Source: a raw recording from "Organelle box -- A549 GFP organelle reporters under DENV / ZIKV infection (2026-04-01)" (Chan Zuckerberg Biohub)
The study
Live A549 human lung adenocarcinoma cells, each well carrying one GFP-tagged organelle marker (SEC61B, TOMM20, EEA1 or CLTA), were imaged in 3D on a spinning-disk confocal, uninfected or infected with Dengue or Zika virus, to follow organelles over time.

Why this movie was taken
It is one uninfected control field (well A1) of 18 with this marker in wells A1 and A2; infected fields were filmed the same way for comparison. It was not chosen for what it shows and may be uneventful. Left: GFP-SEC61B, marking endoplasmic reticulum, as a maximum projection that may not span the whole cell depth (gamma 0.7; the brightest parts can saturate). Right: label-free phase, one plane, reconstructed from brightfield. Only 4 frames, at 0, 6, 12 and 18 h after the first; filming began a few hours after virus was added to the infected wells. Scale 0.352 µm per pixel. There is no nuclear or infection channel, and no correction for bleaching, drift or focus was added. Cells can move, divide or detach unseen between frames. Fields of one well may overlap and are not independent replicates.

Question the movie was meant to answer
In uninfected cells, do the ER marker's distribution and brightness, and cell shape and number, change over 18 h, and if so how?

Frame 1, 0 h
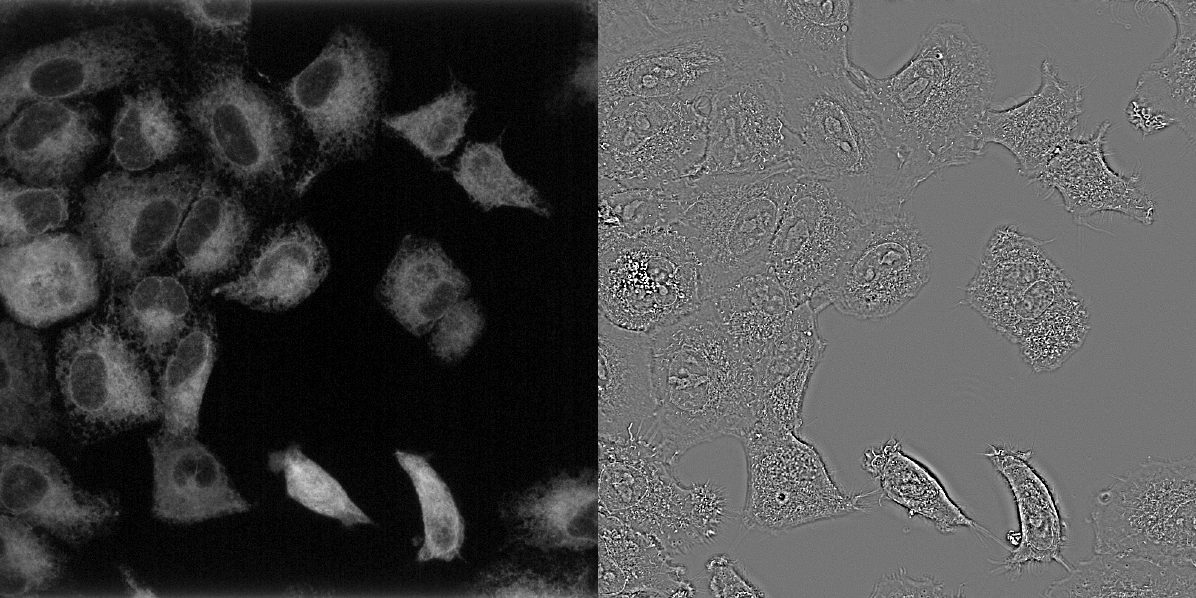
These A549 lung carcinoma cells carry GFP on SEC61B, a small membrane-anchored subunit of the Sec61 channel, through which ribosomes feed new secretory and membrane proteins into the ER. The marker therefore traces one continuous membrane system: the nuclear envelope, dense perinuclear ER, and a peripheral network that microtubules and membrane-shaping proteins keep extended. In other work, Dengue and Zika viruses fold ER membrane into replication compartments (PMC8540793, PMC8435300); this uninfected field shows how much ER and cell shape vary without virus.

The culture is subconfluent, covering about two thirds of the field, with a patch of flat, touching cells bordering open substrate and a few cells lying apart. The ER looks well organised in most spread cells: SEC61B rims a dark nucleus, packs densely beside it and thins into a lacy mesh toward the margin. Some nuclei are notched or lobed, and in one, SEC61B strands cross the nuclear area, probably as envelope folds. ER often fills the hollow of an indented nucleus, perhaps around the centrosome. In the isolated doublet, the larger member may be binucleate: beside its clear SEC61B-free oval, phase suggests a second nuclear outline.

Two narrow, isolated cells are about three times brighter than the field average, probably because their ER is stacked in a thicker body, though higher expression is possible. One large, bright cell within the patch is full of coarse granules in phase, perhaps vesicles or lipid droplets. No cell is clearly in mitosis.

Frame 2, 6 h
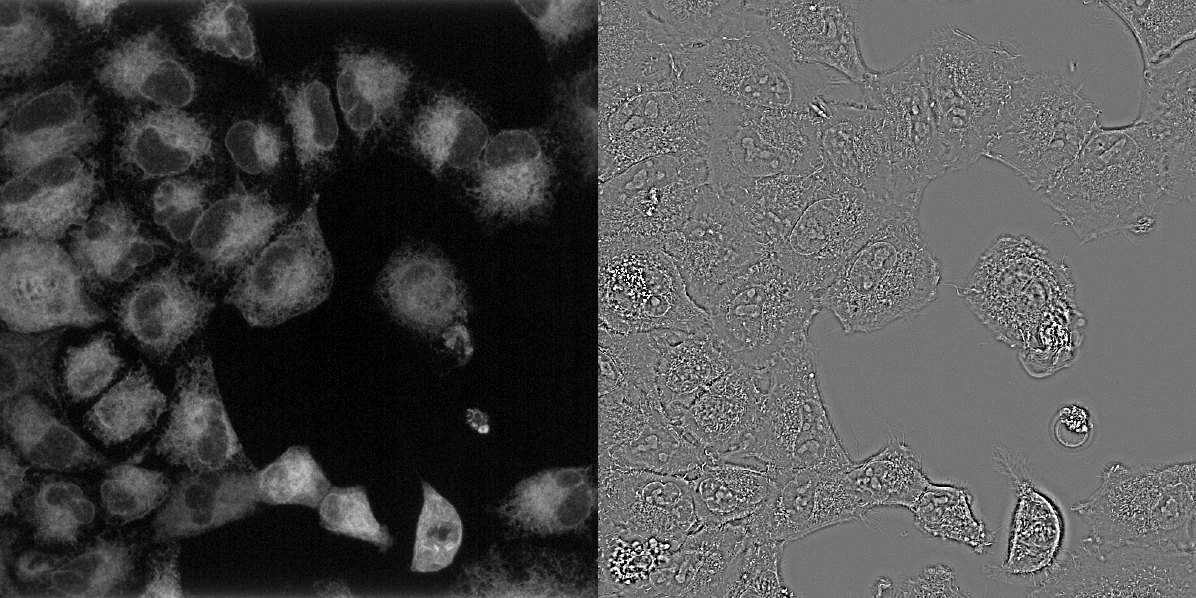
The culture is still growing and closing gaps, from about 29 to about 38 cells by eye, while most cells keep the basic ER layout. The two angular cells at the patch's edge have apparently flattened and spread, and their SEC61B now forms a broad mesh massed on one side of the nucleus. Actin-driven spreading, with microtubules drawing ER outward, would explain this. The edge cell with a tapered tail has also broadened. More nuclei are now deeply notched or lobed.

Where one bright, narrow cell lay, two smaller bright cells now touch each other and the patch. They are probably its daughters, having inherited its labelled ER, though migration cannot be excluded across six hours. Another compact, closely apposed pair with indistinct nuclei has replaced one large cell in the patch, so it too has probably divided. The other bright, narrow cell has contracted into a thick half-moon, its SEC61B gathered into coarse bands beside a dark area. Stacked ER in a retracted cell or early mitotic remodelling could explain this.

Some cells are faring badly without virus. The smaller member of the isolated doublet has apparently collapsed into coarse, SEC61B-bright fragments beside its still-intact partner, suggesting death. In phase that partner seems to hold two abutting nuclei, supporting a binucleate cell. A small round body with clumped SEC61B, absent from that spot before, is probably a dead cell or remnant of unknown origin. A granular clump with little SEC61B on the patch may be another.

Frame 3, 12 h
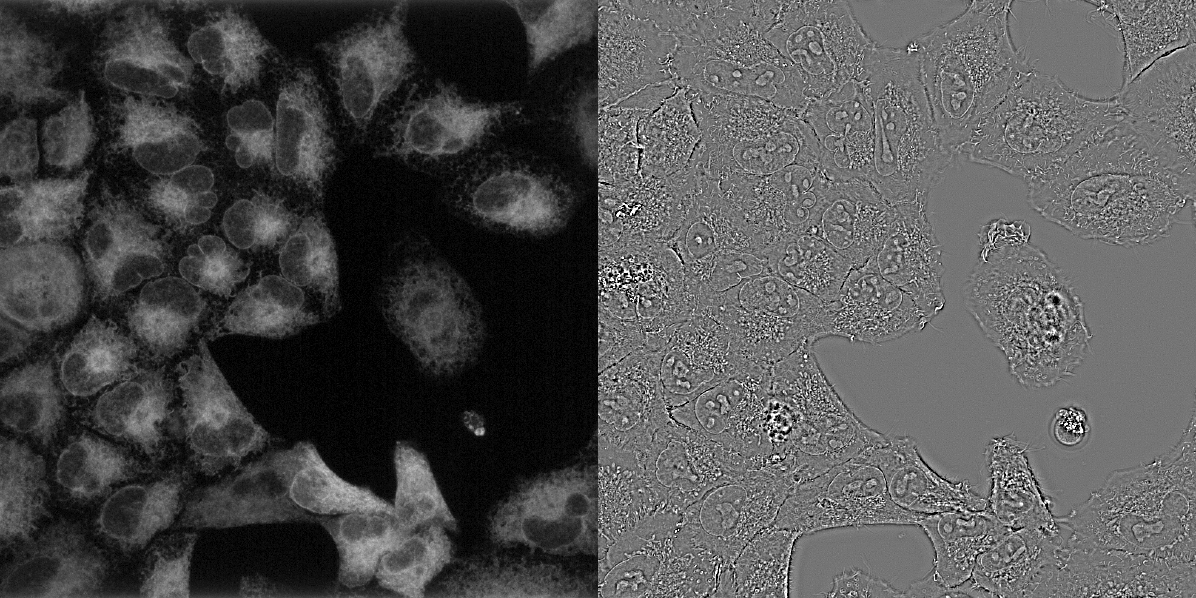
The culture is still crowding by probable division and spreading, with cells now covering about 82% of the field and ER organisation intact in most of them. The close pair in the patch now has clear SEC61B-rimmed nuclei with dense ER beside them, supporting recent division. Another compact pair in the upper patch, with indistinct nuclei, may be newer daughters. The strongly labelled cells have gone from three to about four and now touch, bridging open substrate. One more division would explain this, and the half-moon cell's coarse bands are gone, so they were transient. The cluster's summed SEC61B has risen by roughly half, so these cells are making more labelled ER, and their shared brightness suggests heritable expression as well as thickness.

In several cells, ER converges around a small dark spot beside the nucleus, strikingly so in the hollow of one flower-lobed nucleus. This is probably the centrosome, whose radial microtubules organise the ER, perhaps with Golgi excluding it.

The isolated doublet's survivor has flattened into thinner, dimmer ER. Its neighbour's SEC61B fragments are gone; they may have detached or been engulfed, since coarse bodies now overlie the survivor in phase and hide its nuclei. The round remnant persists but its SEC61B is fainter.

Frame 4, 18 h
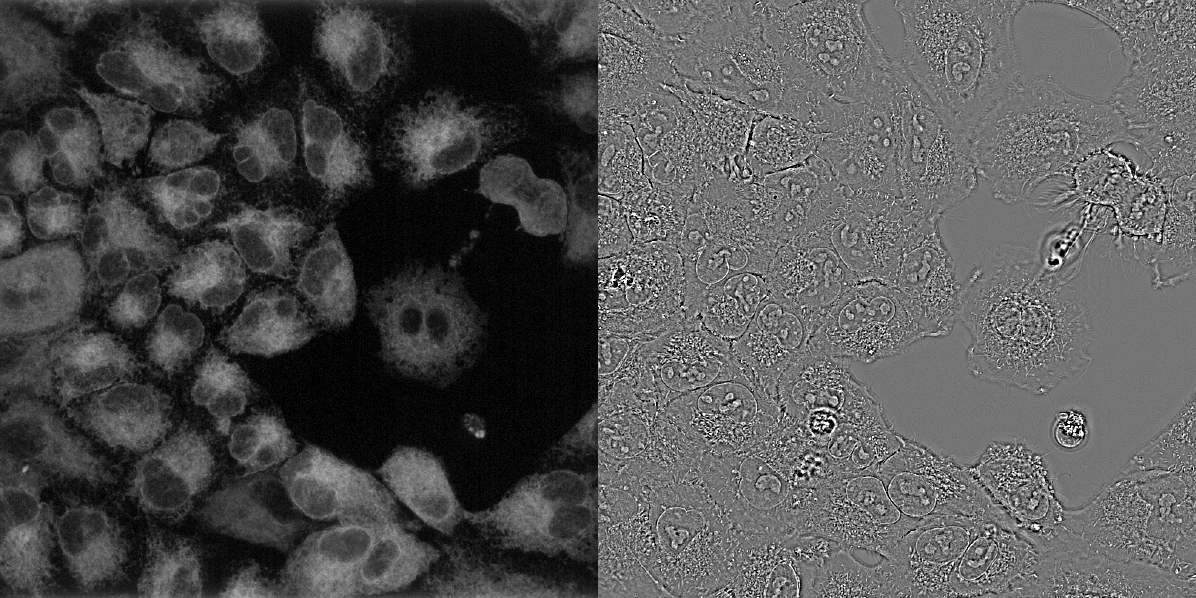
The culture is still dividing and spreading, with about 48 cells by eye and no shared ER collapse or rearrangement. At the far side of the gap, a spread interphase cell has given way to two lobes joined by a waist, with no clear nucleus and finer, more even SEC61B; phase shows a clump in each lobe, perhaps reforming nuclei, and retraction fibres. This is probably cytokinesis, before the ER and nuclear envelopes resume interphase form. Two smaller cells with lobed nuclei occupy the place of one large edge cell, probably its daughters; a round granular body, perhaps dead-cell debris, lies between them. Another close pair, with indistinct nuclei, has appeared in the upper patch.

The four strongly labelled cells have dimmed by about an eighth per unit area while their summed signal changed little, which fits flattening of the same ER. Field-wide SEC61B brightness held steady, so general bleaching is an unlikely main cause. They and their neighbours have closed the lower gap in phase, although ER has not filled the thin margins.

The isolated survivor now shows two clear SEC61B-free ovals inside abutting nuclear outlines in phase. This matches the paired outlines suggested at 0 and 6 h, so it was probably binucleate throughout. Coarse bodies no longer overlie it, while SEC61B-positive beads lie along a strand reaching from the dividing cell. They may be stuck debris or membrane left on its retraction fibres, so engulfment is unproven. The round remnant persists, its SEC61B less than half that at 6 h, as expected if it no longer makes protein, though bleaching or decay could contribute.

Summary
SEC61B labels the ER, which is continuous with the nuclear envelope, dense beside the nucleus and thinner toward the margin. Known microtubule and membrane-shaping machinery maintains this layout, which lasted through the movie in most interphase cells. At 0 h, a loose patch bordered open substrate. By 6 h, cells had spread into gaps, compact pairs suggested recent division, one bright cell had contracted with its ER in coarse bands, and one member of the isolated doublet had apparently collapsed into SEC61B-bright fragments. By 12 h, the bands were gone, one pair had clear SEC61B-rimmed nuclei, and ER converged beside several indented nuclei, probably around centrosomes. By 18 h, a spread cell had become a waisted, two-lobed cell with finer, more even SEC61B, probably in cytokinesis, suggesting temporary ER remodelling. The strongly labelled cells had probably divided, then spread and dimmed. Division, spreading and perhaps immigration thus crowded the patch, while the ER followed each cell's shape and cycle stage. Death stayed sporadic, leaving a round remnant from 6 to 18 h whose SEC61B faded.

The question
Partly. All four frames show the same basic ER distribution, with no shared collapse or clumping. Differences accompany individual spreading, probable division (6, 12 and 18 h), contraction (6 h) or death (6 h). Cell number rose from about 29 to about 48 by eye, counting cells cut by the field edge; migration may contribute. Cell cover rose from about 66% to 88% of the field, so area per cell fell as the patch crowded, while several cells at gaps flattened. Mean SEC61B per cell-covered area stayed within about 7% of its 0 h value, and no part reached the display ceiling, so total signal rose by half mainly because more area held ER. Field brightness therefore shows no strong trend, though focus, thickness and bleaching could offset one another. The strongly labelled cells dimmed throughout, by about a quarter per unit area, and the large granular cell by about a third. Another uninfected field of the same well was equally steady, whereas one from the second well dimmed by about 13%. These few fields at six-hour intervals cannot establish division rates or typical behaviour.

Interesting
1. Lobed nuclei, often with dense ER in the hollow, are present from 0 h, already common by 6 h and conspicuous at 12 and 18 h. In leukaemic HL-60 cells induced to lobulate, lobulation needs microtubules and lobes often surround the centrosome (PMC516025); defective reassembly after mitosis can also cause it (PMC4350100). Both probable daughters of the edge cell were lobed, but one earlier pair was not. The shapes are clear and occur in other uninfected fields; the cause is open. Label centrosomes and lamins, then briefly depolymerise microtubules.

2. The isolated survivor is probably binucleate throughout: phase suggests two nuclear outlines at 0 and 6 h, and SEC61B shows two clear ovals at 18 h. Failed cytokinesis before filming could explain it, but one deeply lobed nucleus could look similar. Confidence is moderate, because debris hides the nuclei at 12 h. A DNA label and full z-stack would distinguish these.

3. Strong SEC61B labelling stays within one small cluster as it apparently grows from two cells to four. Its summed signal rises about 1.7-fold while brightness per area falls, so the cells make more labelled ER as they multiply and flatten. This suggests heritable expression, from clonal differences in the tagged gene or copy number, with thickness adding to brightness. Confidence is moderate that expression differs, low on lineage. Track lineages, normalise total GFP to cell volume, and re-sort bright cells.

